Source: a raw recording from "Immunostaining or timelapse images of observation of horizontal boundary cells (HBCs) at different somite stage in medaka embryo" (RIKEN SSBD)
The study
The authors ask how the dorsoventral boundary of zic1/zic4 expression forms in medaka somites. The dataset collects immunostaining and time-lapse images of horizontal boundary cells at different somite stages.

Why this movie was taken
It is one of the live recordings of the zic1 reporter; no paper text was available, so its exact purpose is inferred. It shows a row of somites in a live, apparently untreated Tg(zic1:GFP) medaka embryo, listed as 24-somite stage (the archive's strain field says b-actin:DsRed, but no DsRed was recorded). The view is probably lateral, dorsal up, posterior probably right. Left: GFP reporting zic1 expression (green), maximum projection of 7 planes 1.08 µm apart. Right: transmitted light, middle plane. Each panel is 354 µm wide (0.692 µm per pixel). There are seven frames about 34.6 min apart (0 to 208 min), but only 0, 174 and 208 min were available; frames 2 to 5 are black placeholders. The three stacks are separate files, presumed to show one embryo. Frames are not registered, and position and focal depth may differ, so cells cannot be followed across the gap and brightness changes may be technical. The brightest GFP may be saturated.

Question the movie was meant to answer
How is the zic1 reporter distributed within the somites, and does its pattern or its border change over time?

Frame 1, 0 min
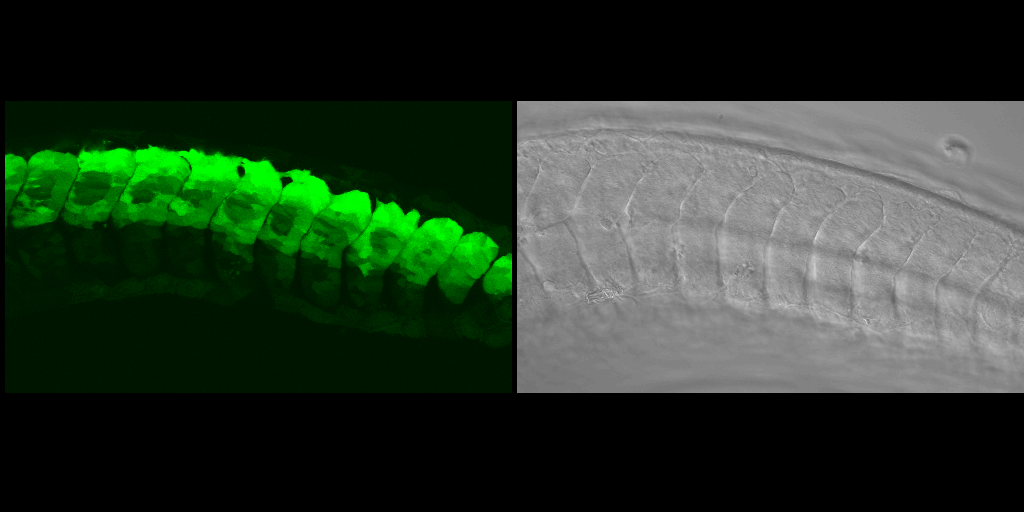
Each somite along this trunk is a block of mesoderm that will make muscle, dermis and skeletal tissue, and its dorsal cells have already taken a different identity from its ventral ones. In other work, zic1 and zic4 give dorsal somite derivatives their character: medaka Double anal fin mutants, whose dorsal somite expression is drastically reduced, develop a ventral-like dorsal trunk (PMC9075960). Signals from the dorsal neural tube and surface ectoderm, opposed by Hedgehog from notochord and floor plate, are thought to help place the domain. Its lower limit should come to match the horizontal boundary between dorsal and ventral muscle; the recording asks whether that limit is fixed or still being refined.

Here the domain is already established, as expected at 24 somites, since zic1 becomes restricted dorsally by about 12 (PMC9075960). The zic1 reporter is strong in the dorsal part of every somite and faint ventrally. The limit falls at a similar level in neighbouring somites but is uneven from cell to cell, with some positive cells reaching lower. Within the domain, anterior and middle somites already have a bright dorsal cap and a dimmer core ringed by brighter cells, perhaps differentiating muscle inside a dermomyotome shell. The posterior ones are more uniform. Because GFP persists, it reports past as well as current transcription. Along the dorsal edge, cap cells of some neighbouring somites already join above the cleft, leaving small dark gaps beneath. Intersomitic boundaries are complete and bend near mid-height, an early chevron shape. Somites probably get younger posteriorly, so the row also samples developmental age.

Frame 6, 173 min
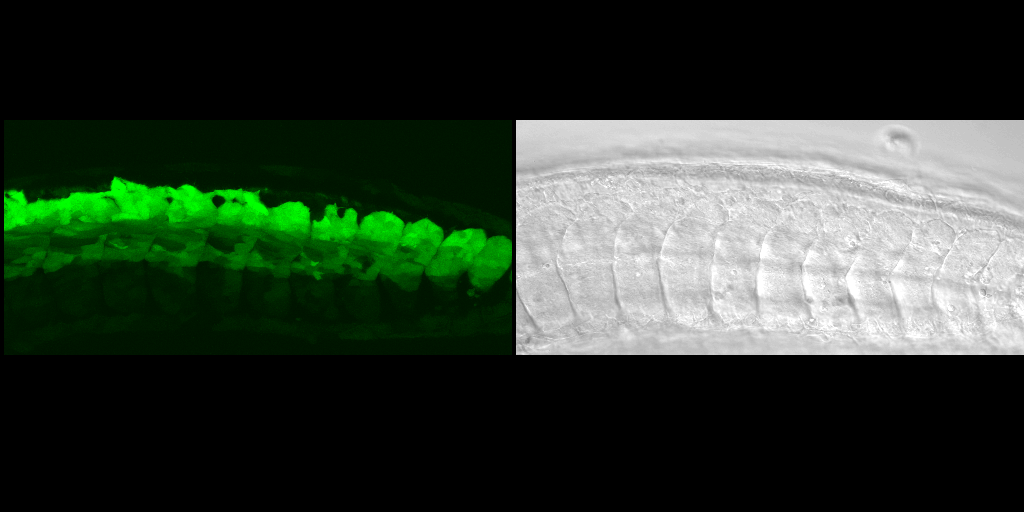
Differentiation has progressed toward the tail, and the contrast between the dorsal cap and the rest of the zic1 domain has deepened. The same somites can be recognised by their dark gaps, a notched dorsal edge and an odd bright cell at the limit. In five of them, the lower zone has lost about a third of its reporter relative to the cap, a comparison less sensitive to overall brightness. One somite that was nearly uniform at 0 min now has a dim core. Long, dim cells aligned with the body axis lie beneath the cap; the darkest span up to about 35 µm, nearly a somite, so they are probably elongating muscle fibres. They may lower zic1 transcription or dilute inherited GFP. In other medaka work, zic1 later narrows to the most dorsal somite cells (PMC9075960). A different focal depth could exaggerate the contrast. The most posterior, probably younger, somites remain more uniform.

The ventral limit has not clearly moved. Ventral cells remain faint, and the limit still steps by about a cell, so refinement is not demonstrated. In the middle and posterior somites, the intersomitic boundaries bend into clearer chevrons, their ventral limbs now slanting backward.

Along the dorsal edge, the bridges above the clefts persist from 0 min: one gap has grown from about 40 to 50 µm² while its neighbour has shrunk to about 10. A thin process, a few micrometres long, now runs from one cap peak toward the next. Dermomyotome cells at this edge begin to extend protrusions around the 22-somite stage in other medaka work (PMC9075960), so these are probably the same cells.

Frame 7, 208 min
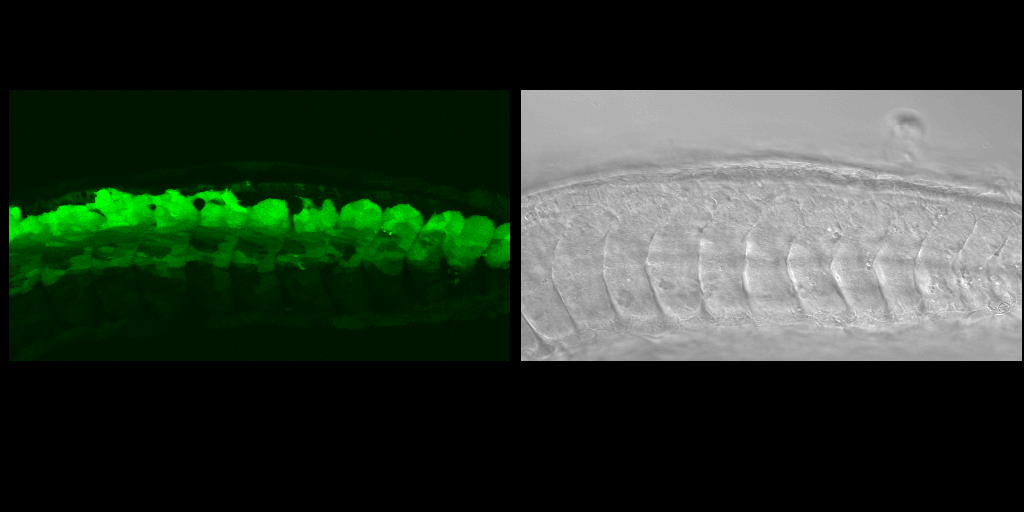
The zic1 domain keeps its layout in the older somites over this half hour, while internal dimming appears in younger ones. Anterior and middle somites still have a bright dorsal cap over long, dim, probably elongating muscle cells. In the two somites behind them, the core has dimmed relative to the cap and now looks mottled. This fits a wave of muscle differentiation moving toward the tail. Recurrence of the older pattern makes a one-frame focal artefact less likely, although focus can still affect how dim the cells look.

The ventral limit remains uneven by about a cell and lies close to the chevron bend of the intersomitic boundaries, where the horizontal boundary is expected. Positional identity and muscle architecture therefore roughly coincide here, but no sharpening or shift of the limit is evident. The chevrons of the middle and posterior somites remain clearly V-shaped.

Dorsal-edge cells are visibly protrusive. In the notched somite, one cap peak has become hooked, sending a thin process about 5 to 7 µm forward over the cleft, and the thread between its peaks is no longer seen. This is within the small class, under 8 µm, described for dermomyotome cells (PMC9075960). The dark gaps and bridges persist. The cap as a whole shows no measurable dorsal advance, so the protrusions are seen but migration over the neural tube is not. The row's displacement in the field could be embryo growth or drift.

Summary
The somites keep a dorsal identity domain marked by the zic1 reporter while their tissue is reorganised into muscle. In other work, zic1/zic4 give dorsal somite derivatives their character (PMC9075960). At 0 min the domain is already in place: reporter is strong dorsally and faint ventrally in every somite, and anterior and middle somites already have a bright cap above a dimmer, ringed core. By 173 min recognisable somites show a stronger contrast, with the lower zone down by about a third relative to the cap, and a somite that was nearly uniform has gained a dim core. Long, dim cells aligned with the body axis lie under the cap, probably elongating muscle fibres that dilute inherited GFP or transcribe less zic1. At 208 min the older somites are unchanged, and dimming has appeared in the next two toward the tail. Meanwhile the chevrons of middle and posterior somites become clearer, and cap cells extend thin processes while bridging the clefts. The ventral limit stays near the chevron bend. The steps between 0 and 173 min were not seen, and differences in focal depth may contribute.

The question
The movie answers this partly. All three frames show the reporter concentrated in dorsal somite cells, with a ventral limit at a similar level in neighbouring somites. The pattern inside the domain changes: cap and lower zone grow more different, and the dim core spreads to younger somites. The ventral limit shows no clear shift or sharpening and remains uneven by about a cell. A one-cell adjustment could be missed, because somites can be matched across the gap by landmarks but most cells cannot, and projection blurs the edge. Persistent GFP could also hide recent loss of zic1 transcription, so a stable reporter limit does not prove stable expression.

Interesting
1. The dim core appears first in older somites and then in younger ones. Dorsal muscle precursors may lower zic1 as they differentiate, while cap cells retain it. I am fairly confident of the pattern, but less so of its cause, since a deeper optical slice would also show more myotome and less dermomyotome. Deep stacks with myosin staining and zic1 intron probes would separate focus, reduced transcription and GFP dilution.

2. Cap cells bridge neighbouring somites over dark gaps at all three times, and one gap grew while another shrank. The gaps could hold reporter-negative cells, perhaps neural crest or vessel cells, or be spaces between loosening cells. I am confident that they recur, but not of their contents. Membrane labelling with crest and endothelial reporters would identify them.

3. Thin processes of cap cells are rearranged between 173 and 208 min without any advance of the cap. In other medaka work, dermomyotome protrusions help guide the dorsal muscle over the neural tube (PMC9075960), so this may be the start of that process. Imaging every few minutes would show whether they pull the cap dorsally.

4. The reporter limit lies near the chevron bend, so positional identity and muscle architecture may be coupled. The coincidence is approximate and shows no causation. Imaging chevrons and horizontal boundary cells in Double anal fin mutants would test whether zic1/zic4 loss moves or disrupts either one.

